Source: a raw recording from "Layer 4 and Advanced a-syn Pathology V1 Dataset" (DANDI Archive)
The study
Alpha-synuclein preformed fibrils, which seed Lewy-like aggregates, were injected into mouse primary visual cortex (V1), and neuronal calcium was imaged there in vivo months later. The collection was made to follow activity in layer 4 (3-6 months) and at an advanced stage of pathology (11-13 months, Thy1-jRGECO1a mice).

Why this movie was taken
It is one of many recordings, not chosen for what it shows, and may be uneventful. It is a visual stimulation run (labelled DG, read as drifting gratings) in a live Thy1-jRGECO1a mouse at 12 months; stimulus times are not stored, and the file does not say whether this mouse got fibrils or was a control. Two-photon imaging of jRGECO1a, a red calcium indicator in excitatory neurons, brighter when they fire; it does not label aggregates. Left: fluorescence, fixed contrast. Right: same field, dF/F above each pixel's 30th percentile in this clip, black 0% to white +43%; fine speckle is noise, embossed edges are tissue motion. A 59.6 s excerpt, 150 frames about 0.4 s apart, each averaging 4 raw frames (10 Hz), rigidly aligned and smoothed in time and space, so brief events are blurred. Scale not recorded; orientation may be rotated or mirrored.

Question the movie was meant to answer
During a visual stimulation run, does calcium signal change in this V1 field, where, when, and together or separately?

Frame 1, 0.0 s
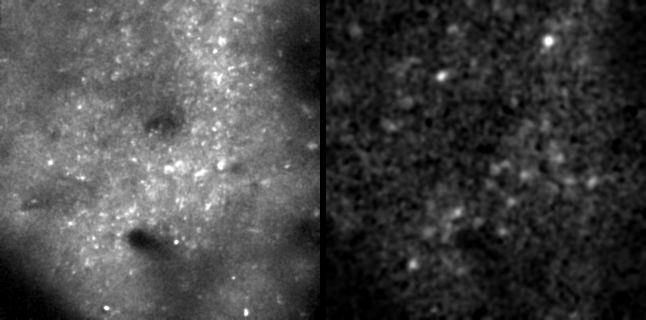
This is a patch of visual cortex in a living, year-old mouse, where Thy1-driven jRGECO1a reports calcium in excitatory neurons. When such a neuron spikes, voltage-gated channels admit calcium and the indicator brightens; once firing stops, pumps clear the ion and the signal halves within 110–180 ms in Thy1-jRGECO1a lines [PMC6181368]. A signal that lasts a second or more therefore probably means continued firing. In healthy V1, drifting gratings recruit neurons tuned to their orientation and direction, so different cells should light up as the stimulus changes, while running and arousal shift many together. Alpha-synuclein aggregates could disturb that balance, but this animal's treatment is unknown.

The labelled tissue is mostly diffuse neuropil, a mesh of dendrites and axons, sprinkled with bright puncta. Unlabelled dark hollows are probably blood vessels, and the dark margins probably lie beneath larger surface vessels that block light. Some steady puncta may be processes or swellings, jRGECO1a trapped in lysosomes, as known in these lines [PMC6181368], or lipofuscin, which accumulates with age; brightness alone does not mean activity.

Activity now is sparse. Two compact, well-separated sites stand far above their own baselines, probably small somata or cut dendrites, while weaker spots scatter through the punctate central neuropil and near the lower vessel. Most of the field sits near baseline, so there is no field-wide activation, and one frame cannot tie these sites to a grating.

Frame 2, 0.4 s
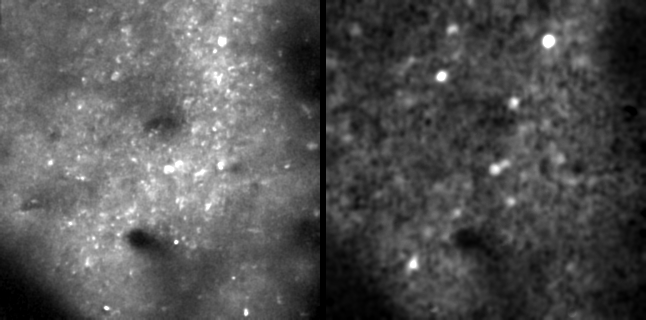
Several neurons or their dendrites are now taking up calcium together, on top of a weaker rise in the neuropil. The two sites already active climb further, so they are probably still spiking, with calcium entering faster than pumps clear it. A third compact site emerges below them, an adjoining pair in the central punctate neuropil strengthens from a faint start, and the site left of the lower vessel brightens. The touching pair could be two parts of one dendrite or two neighbouring processes.

Recruitment is selective: some weak spots right of centre fade during the same interval. The diffuse lift probably sums small signals from many dendrites and axons, as shared visual input or arousal would produce. The lower vessel and dark margins stay low, which favours a tissue signal over a uniform brightness change, though slight axial motion could contribute. Compact sites growing in place are harder to explain by motion. A grating onset is possible but untested.

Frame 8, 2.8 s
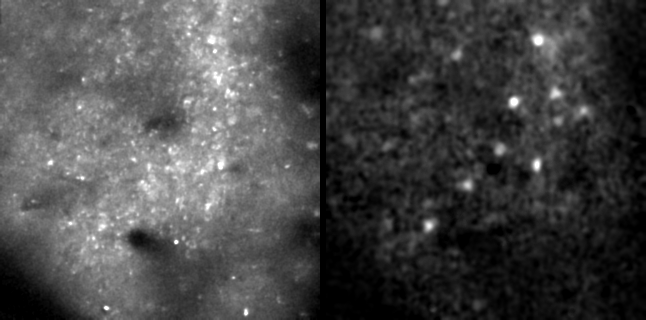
The active set is turning over: different neurons or processes take up calcium in sequence, while the diffuse neuropil rise subsides. The upper-left site and the central pair decay within about a second, as does the site left of the lower vessel. This is compatible with spiking stopping and pumps clearing calcium, though temporal smoothing blurs the true decay.

The strong upper-right site outlasts them, fading after 1.6 s, and a close neighbour brightens by 2.8 s, probably a separate process because nearby sites do not shift with it. Beside the lower vessel, a new site rises from 1.6 s, peaks around 2.0–2.4 s and declines. A central site and one right of it peak near 2.4 s; another right of centre strengthens only at 2.8 s. Two sites, including the one below the original bright pair, dim and recover, suggesting repeated firing.

These staggered rises argue against a single synchronous response. Differing tuning or phase within a grating could produce them, as could spontaneous firing.

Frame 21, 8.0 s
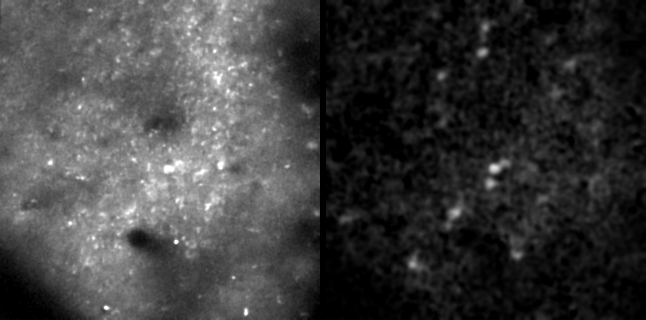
Different neurons or processes keep taking turns, but a subset now fires again together. By 3.6 s most sites active at 2.8 s have fallen or gone dark, including the strong one above centre, so their firing has probably stopped and pumps have cleared the calcium. Around 4.0–4.4 s a site in the upper left peaks sharply alongside the central pair and a site just above the lower vessel. All are weak or quiet at 6.4 s, and all rise again by 8.0 s, the upper-left one weakly. The main central site sits at its floor at 2.8 and 6.4 s, so it is switching between rest and activity. The opening frames held the same sites, so three joint episodes now lie about 4 s apart. Shared input, perhaps a repeating visual stimulus, could explain this, though three cycles do not prove it.

The diffuse neuropil follows a different course, lifting around 5.6–6.4 s, mostly in the upper and left tissue, then dropping to a low by 8.0 s while compact sites stand out. Weak activity across many axons and dendrites, perhaps with arousal, probably drives that lift; slight axial motion may add to it.

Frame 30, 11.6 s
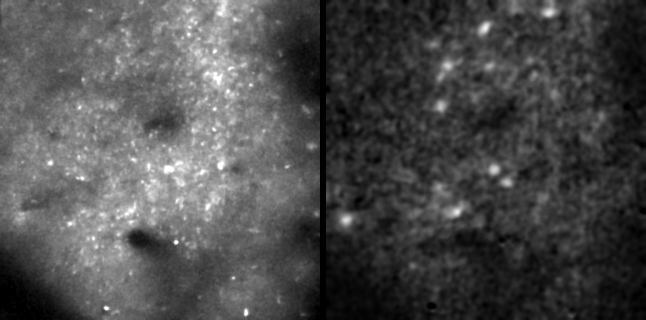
Firing in this patch nearly stops, passes through other neurons or processes, then returns to part of the earlier group. By 8.8 s most sites from 8.0 s have faded and the neuropil is near its floor, lowest in the left tissue. An upper-right site peaks at 9.2 s, and a process left of the central hollow brightens over 9.2–9.6 s. A site near the top is strongest around 10.0–10.4 s, then declines over the next second, as a burst followed by calcium clearance would.

At 11.6 s the main central site, silent at 10.4 s, and the site above the lower vessel are active together again. Their joint episodes near 0.4, 4.4, 8.0 and now 11.6 s fit a cycle of about 4 s. Visual-stimulation runs from this and other mice in this dataset share a 4.0 s cycle that two spontaneous runs lack, so the stimulus probably paces this group. The central site's close partner is now a different one, favouring separate processes.

Unlike at 8.0 s, the neuropil rises broadly with this episode, consistent with shared input or arousal, though axial motion may contribute.

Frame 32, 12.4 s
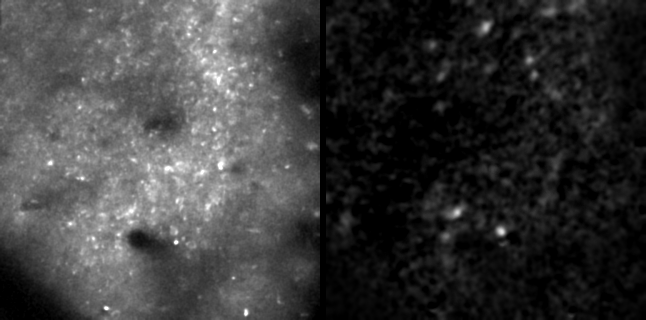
The shared episode ends, and the cells that fired together now separate. At 12.0 s the main central site and its partner are still raised, as is the far-left site, though weaker; by 12.4 s the pair has gone and the far-left site has nearly gone, so their firing has probably stopped and calcium is being cleared. The site above the lower vessel and one near the top stay active, suggesting longer firing. The central and above-vessel sites may therefore share a trigger without sharing a full time course.

Other processes take over: two neighbours in the upper right strengthen by 12.0 s and persist, and a compact site right of the lower vessel appears at 12.4 s. It lies beside a bright punctum with slight motion edges, so its rise is less certain.

The neuropil drops abruptly between 12.0 and 12.4 s, most in the left and central tissue. Loss of shared input could explain this, but so broad and fast a fall may include axial motion.

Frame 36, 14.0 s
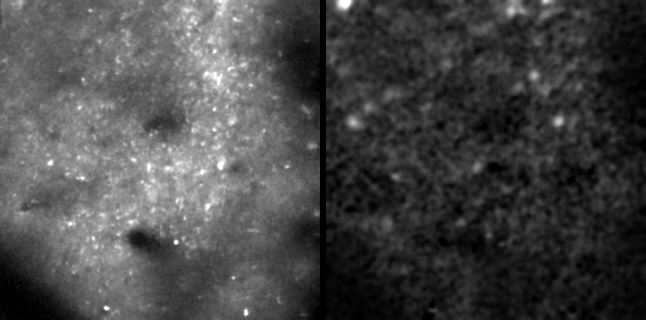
Firing passes to a new, dispersed set of processes while the earlier group goes quiet. The site near the top and the one above the lower vessel fade over 12.8–13.2 s. The compact site right of that vessel peaks at 12.8 s and is gone by 13.6 s; its rise and graded decline now favour a real calcium transient. The lower of the two upper-right neighbours outlasts its partner, peaking around 13.2–13.6 s. One site right of centre and another at the far left then strengthen in place, with a weaker neighbour joining the latter by 14.0 s, probably as their own firing admits calcium.

The neuropil rebounds abruptly at 13.2 s and lifts further by 14.0 s. Shared input or arousal could contribute, but a bright spot beside a dark one in the central puncta appears at the same step, pointing to a tissue shift. That strengthens the motion explanation for the preceding fall and leaves the sudden upper-left corner signal ambiguous: an active cell, or one moved into view.

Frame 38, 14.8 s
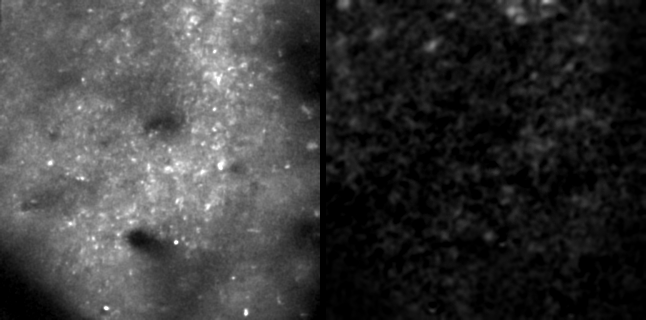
The firing of the last episode ends, and most of this patch falls back to baseline. The site right of centre is nearly gone by 14.4 s, while the far-left site and its neighbour dim more gradually and disappear by 14.8 s. Their spiking has probably stopped, with pumps clearing the calcium. A weak site beside the lower vessel is clearest at 14.4 s and then fades. The main central site stays quiet.

The neuropil declines slightly at first, then drops steeply between 14.4 and 14.8 s, most in the left and central tissue. The dark spot among the central puncta vanishes at that same step, and the corner signal weakens sharply, so the tissue has probably shifted back; waning shared input may add to the fall.

Against this decline, a compact upper-left site brightens at 14.8 s, probably through its own firing. The cluster at the top edge persists and spreads among neighbours, but alignment near the border makes that less certain.

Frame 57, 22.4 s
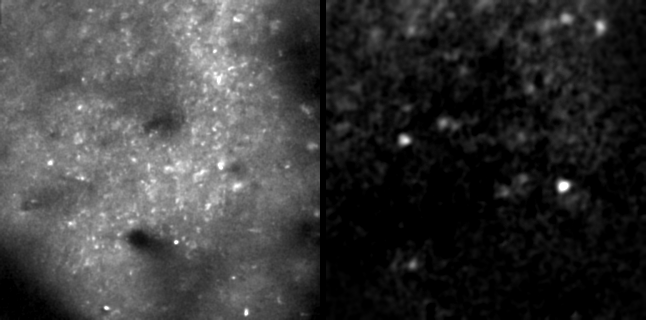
The patch leaves its lull with a local burst: by 16.0 s several neurons or processes in the central puncta and around the lower vessel take up calcium together, while much of the left tissue stays low. Shared input or similar tuning could recruit such a neighbourhood. Most have faded by 17.2 s, but those bordering the vessel last longer, so the group again separates.

By 18.4 s the neuropil has risen broadly and activity reaches the top and upper left, where the site active at 14.8 s strengthens again. By 20.0 s the neuropil falls back, yet a site right of the lower vessel and a close pair right of centre are strong, favouring real firing over motion. The brighter of that pair is quiet at 21.2 s and strong at 22.4 s without its partner, so the two are probably separate.

The burst at 16.0 s and the strong central and right-of-vessel signals at 20.0 s continue the spacing of about 4 s, although the above-vessel site is weaker and earlier the second time. This strengthens stimulus pacing as the shared drive. The central site is also raised at 18.4 and 21.2 s before going quiet at 22.4 s, so not all of its firing follows the cycle.

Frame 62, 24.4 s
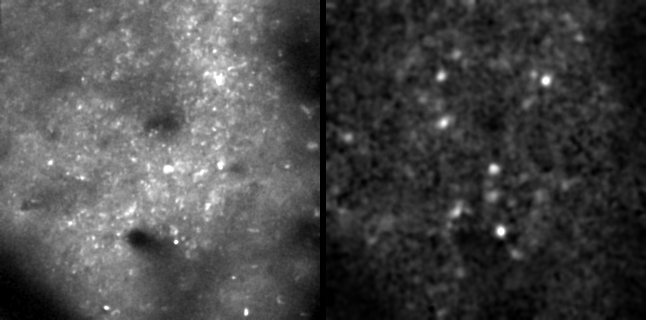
The patch goes quiet, then a new ensemble recruits in steps. The strong neuron or process right of centre dims over 22.4–23.2 s, as calcium clearance after firing would produce, and the left site fades with it. By 23.2 s the neuropil is near its floor, though a site near the top and a short curved signal among the bright upper-right puncta persist; the latter could be an active process or a motion edge.

The central site restarts first, at 23.6 s, and peaks at 24.0 s, when the above-vessel process, an upper-left site and, weakly, one right of the lower vessel join. That last site strengthens by 24.4 s, as sites left of the hollow and in the upper right switch on. Diffuse neuropil rises alongside, suggesting shared input or arousal, perhaps with some axial motion.

Central and above-vessel activity coincide again one 4 s step after the 20.0 s episode, which supports a common stimulus-paced drive. The right-of-vessel process climbs slightly later than the above-vessel one, as it did near 12 s, so the members respond to that drive with their own delays.

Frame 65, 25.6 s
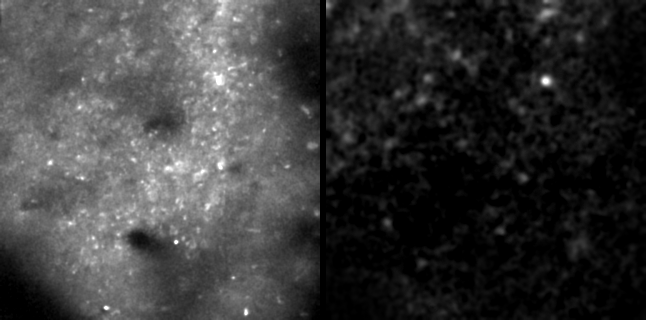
The ensemble that switched on in steps now switches off in roughly the same order, leaving the patch almost silent. The central site, which started first, is already faint by 24.8 s, and the upper-left and above-vessel processes weaken with it. Meanwhile, the later recruits left of the hollow, right of the lower vessel and in the upper right climb further, so they are probably still spiking. The left-of-hollow process fades first, at 25.2 s. The one right of the vessel has nearly gone by 25.6 s, and only the upper-right site still stands out, dimming. Staggered offsets suggest that each process follows its own firing period, perhaps within one shared drive, and that pumps then clear its calcium.

The neuropil falls progressively, lowest in the central and lower tissue. Waning shared input could explain this, but a signal appearing at the top edge and the upper-left corner brightening suggest some tissue shift as well. Opposite changes among compact sites are harder to attribute to motion.

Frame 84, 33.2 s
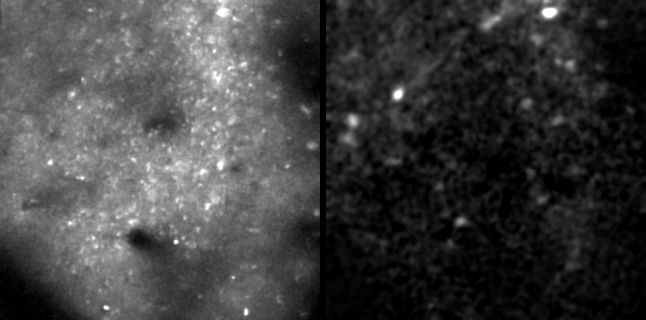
Activity moves between neighbourhoods: first a central and lower group, then, after a near-silent gap, the upper and left tissue. The upper-right site is gone by 26.8 s, leaving a nearby curved process. At 28.0 s the central site, those above and right of the lower vessel and weaker neighbours take up calcium while the upper tissue stays dark. This falls one more 4 s step after 24.0 s, so stimulus-paced drive probably reaches this neighbourhood selectively. The central site and its partner are only weak at 29.6 s, when a close pair near the top appears; by 32.0 s one site right of centre remains.

Around 32.4 s the above- and right-of-vessel processes rise only weakly, by about 8% over their surroundings, and the central one does not respond, so response size varies between cycles. At 33.2 s a site at the top edge, an upper-left site and a far-left pair are active, with raised neuropil. A faint line runs from the upper-left site toward an elongated signal near the top, probably one dendrite or axon filling with calcium along its length, though a motion edge is possible. The site still bright above the vessel is a close neighbour of the earlier one, which has already faded, so it is not evidence about coupling to the central site.

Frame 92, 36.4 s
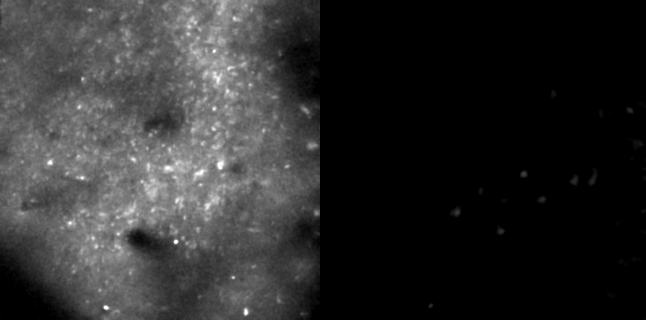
Firing first passes from the upper and left tissue to other processes, then the whole field loses signal too uniformly for neuronal silence alone. The top-edge, upper-left and far-left sites weaken from 33.6 s and are gone or faint by 34.4 s, when an upper-right process and one at the lower vessel's edge brighten strongly. Both persist through 35.2 s, joined from 34.8 s by a site near the top, so separated neurons or processes probably share a firing period. The faint line vanishes by 33.6 s while the upper-left site stays bright, weakening the idea of one continuous process.

Between 35.2 and 36.4 s the fluorescence falls below baseline nearly everywhere, by 6–9% in the tissue and by about 11% inside the unlabelled lower vessel and in a shadowed margin. A drop shared with places that hold few labelled processes is not mainly loss of firing; an axial tissue shift or absorption by a changed blood volume is more likely. Against that drop, the central and above-vessel sites and their neighbours stand out at 35.6–36.0 s, two 4 s steps after 28.0 s. Their usual timing favours real, stimulus-paced calcium entry over a changed focal plane. They dim by 36.4 s.

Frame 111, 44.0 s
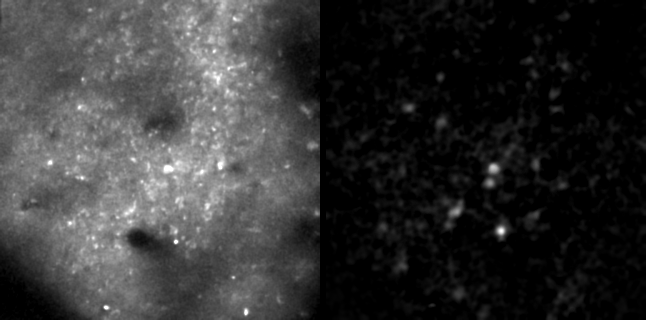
The central neuron or process stays intermittently active as neuropil recovers from its low and the surrounding ensemble changes. A row of sites running right from it is active at 37.6 s and largely fades by 38.8 s. At 40.0 s it is strong alongside an adjoining partner, with weaker sites below and only small responses above and right of the vessel; by 41.6 s the partner is gone but the central signal persists, so the two probably fire separately. A top-edge site is then active, giving way to scattered upper sites by 42.8 s.

At 44.0 s the central site is strong again with a different neighbour, joined by sites above and right of the lower vessel and two in the upper left. The peaks at 40.0 and 44.0 s keep the 4 s spacing, so stimulus-paced drive probably recruits this ensemble, with each member's response varying between cycles: the right-of-vessel process reaches about 11% over its surroundings at 40.0 s and 34% at 44.0 s. A change of grating direction or of arousal could produce that difference.

Neuropil rises lower and left first, then upper left, as shifting input could produce, though residual axial motion may contribute.

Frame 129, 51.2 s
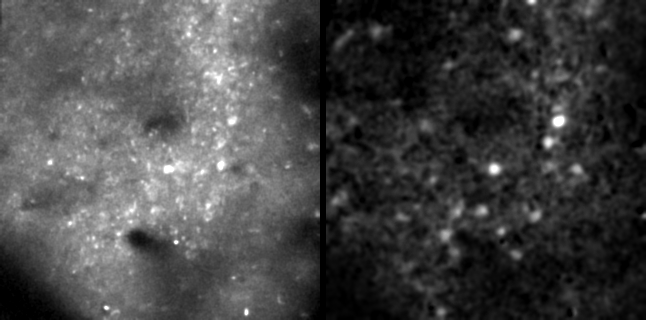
After the 44.0 s ensemble shuts off, small groups take turns firing until many neurons or processes join a broad episode. By 45.2 s the earlier sites are silent and neuropil is near its floor. At 46.4 s a process left of centre loads strongly with calcium, a short tail suggesting signal along a dendrite or axon, though a motion edge is possible. It fades as a group above and right of the lower vessel strengthens at 47.6 s. By 48.8 s activity is sparse, mainly near the top and far left.

This group is not the usual one: its above-vessel member is a neighbour of the earlier site, which stays near its floor, as does the central site, until after 48 s. The paced pair therefore skips a cycle, as tuned neurons might when a stimulus does not suit them. The central site is active briefly at 49.2–49.6 s.

A diffuse band rises left of the hollow over 49.6–50.0 s, and a pair right of it is just detectable. At 51.2 s that pair is strong, the central and above-vessel sites return together near the next 4 s step, and neuropil lifts broadly. Shared visual input or arousal probably drives this; dark specks beside upper-right puncta suggest tissue shift adds to it.

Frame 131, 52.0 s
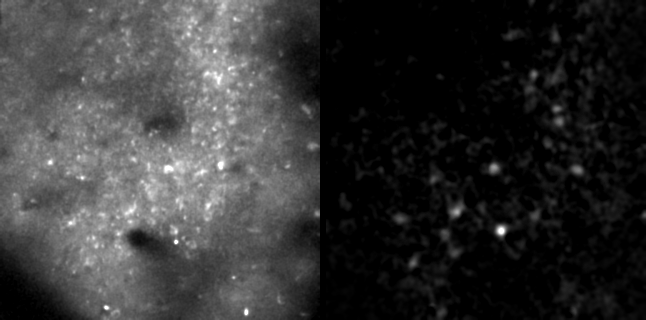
The broad episode breaks up as its members stop firing at different times, while one process beside the lower vessel starts late. The upper-left sites and one of two neighbours above the vessel are already fading at 51.6 s, when the central site and the brighter of the pair right of the hollow are still strong. Both then dim by 52.0 s, the pair more steeply, as spiking probably wanes and pumps clear calcium. The process right of the vessel goes from faint to bright by 51.6 s and stays so, and the other above-vessel neighbour outlasts its partner. Those two neighbours therefore probably fire separately within one shared drive.

The neuropil falls modestly at first, then abruptly by 52.0 s, most in the upper left. The dark specks beside the upper-right puncta largely vanish at that step, so the tissue has probably shifted back, adding to any loss of input and perhaps exaggerating the pair's decay. The late process holding bright through this drop favours real firing.

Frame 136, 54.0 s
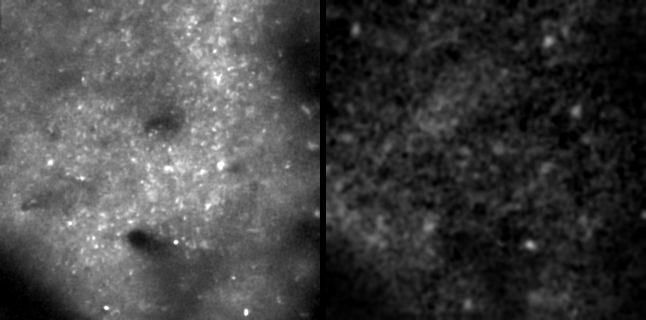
The patch falls into one of its deepest lulls, then recovers from particular neighbourhoods outward. By 52.4 s the central process is no longer visible and the late-starting one beside the lower vessel has dimmed, almost vanishing by 52.8 s, as calcium clearance after firing would produce. Neuropil drops below baseline nearly everywhere, so an axial shift may deepen this silence.

Diffuse signal returns first in a band above and left of the hollow and in the lower-left tissue, builds through 53.6 s, and by 54.0 s has spread across the field. The band also led the rise at 50.0 s, suggesting that its axons and dendrites receive shared input early, although a repeatable tissue movement could mimic this.

The central site and a neighbour reappear at 53.2 s, but the central one fades by 54.0 s as neuropil climbs, so its firing is partly separate. A different process, farther right of the vessel, brightens at 53.6 s and persists, while others near the top and upper right emerge.

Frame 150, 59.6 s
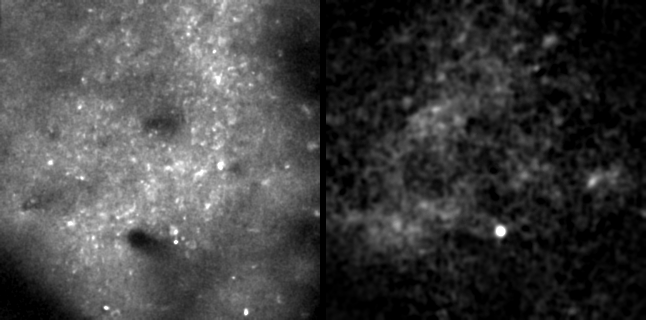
Neurons or processes keep firing in small, changing groups to the end, on a neuropil level that rises and falls separately. The process farther right of the vessel is silent by 54.8 s, when an upper-right site, faint before, loads strongly with calcium. That site wanes, is not evident at 57.6 s and returns at 58.8 s, suggesting repeated firing. Around 56.0 s the above-vessel site peaks with a faint central signal, one 4 s step after the 52 s episode, while the process right of the vessel stays silent. Neuropil lifts broadly at 56.8 s, but two sites near the top and one at the bottom edge peak at 57.6 s as it subsides.

At 58.8 s signal collapses across the right and lower tissue while the diffuse band persists, as it has since about 53 s. An uneven axial shift probably contributes, strengthening the motion explanation for the band. By 59.6 s neuropil has recovered, an elongated far-right process is active, and the process right of the lower vessel is intensely bright again, as the next 4 s step arrives. Its steady neighbouring punctum stays put, favouring real calcium entry. The above-vessel pair is only weakly active and the central site is dark.

Across this excerpt, activity is sparse and intermittently shared, but a small group keeps a 4.0 s beat that is probably stimulus-paced. Without stimulus times, the direction that drives each cycle is unknown and other transients cannot be separated from spontaneous firing.

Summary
In V1, spiking opens calcium channels, jRGECO1a brightens, and pumps then return calcium to rest. Over this minute, excitatory neurons or their processes fired in small, changing groups on a diffuse neuropil signal. A small group, mainly central, above and right of the lower vessel and, less strongly, in the upper left, brightened about every 4.0 s, from 0.4 s through 4, 8, 12, 16, 20, 24, 28, 36, 40, 44, 52 and 56 s. Responses were weak near 32 s, and the central and above-vessel sites skipped the 48 s step. Which members joined and how strongly varied: the right-of-vessel process ranged from no response to about 58% over its surroundings. Other sites, some as strong, fired off this beat. A repeating stimulus probably recruits the group, with each member's tuning and state setting its response.

Neuropil rose and fell independently of the 4 s beat. Its abrupt drops near 12.4 and 14.8 s probably include tissue motion; the one at 36.4 s was shared by an unlabelled vessel and a shadowed margin, so it was mostly not neuronal. The movie ends with the process right of the vessel intensely active while the central site is quiet (59.6 s).

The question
Yes, in part. Calcium signal clearly changes: compact sites brighten and dim in place throughout, mainly in the central puncta, around the lower vessel and in the upper tissue. They act both together and separately. Nine sites follow a 4.0 s period, and seven of them peak within about half a second of each other; at other periods between 2.5 and 6.7 s, at most one site does so. In three other visual-stimulation runs of this dataset 14, 36 and 106 sites share the same period, and in two spontaneous runs, one from this mouse, none does. Stimulus pacing is therefore very likely, although stimulus times are not stored. No synchronous activation recruits the whole field. Broad neuropil changes are less certain because of motion. Grating direction and tuning cannot be read, and no effect of fibrils can be inferred.

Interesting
1. The central and above-vessel sites share the 4 s beat and correlate (r = 0.53, above every time-shifted comparison), while the central site's close neighbour differs at 11.6, 40.0 and 44.0 s. This could mean a small core with common visual input and variable members, or branches of one cell; their skipped and unequal responses fit neither uniquely. Logged stimulus times, and tracing branches in a volume stack, would test it.

2. A diffuse band left of the central hollow led neuropil rises at 50.0 and about 53 s, then stayed about 9–11% above its surroundings to the end. It could mark axons receiving early or sustained input, but repeatable tissue movement is equally plausible. Imaging a calcium-insensitive second marker with running and pupil recordings would separate these.

3. The process right of the vessel responds at most 4 s steps, with the largest transients at 20.0, 24.8, 52.0 and 59.6 s. Preference for some grating directions would explain such uneven responses; changing arousal could too, and unusual excitability is speculation. Repeated gratings with logged directions, compared between fibril and control mice, with later aggregate staining, would test it.

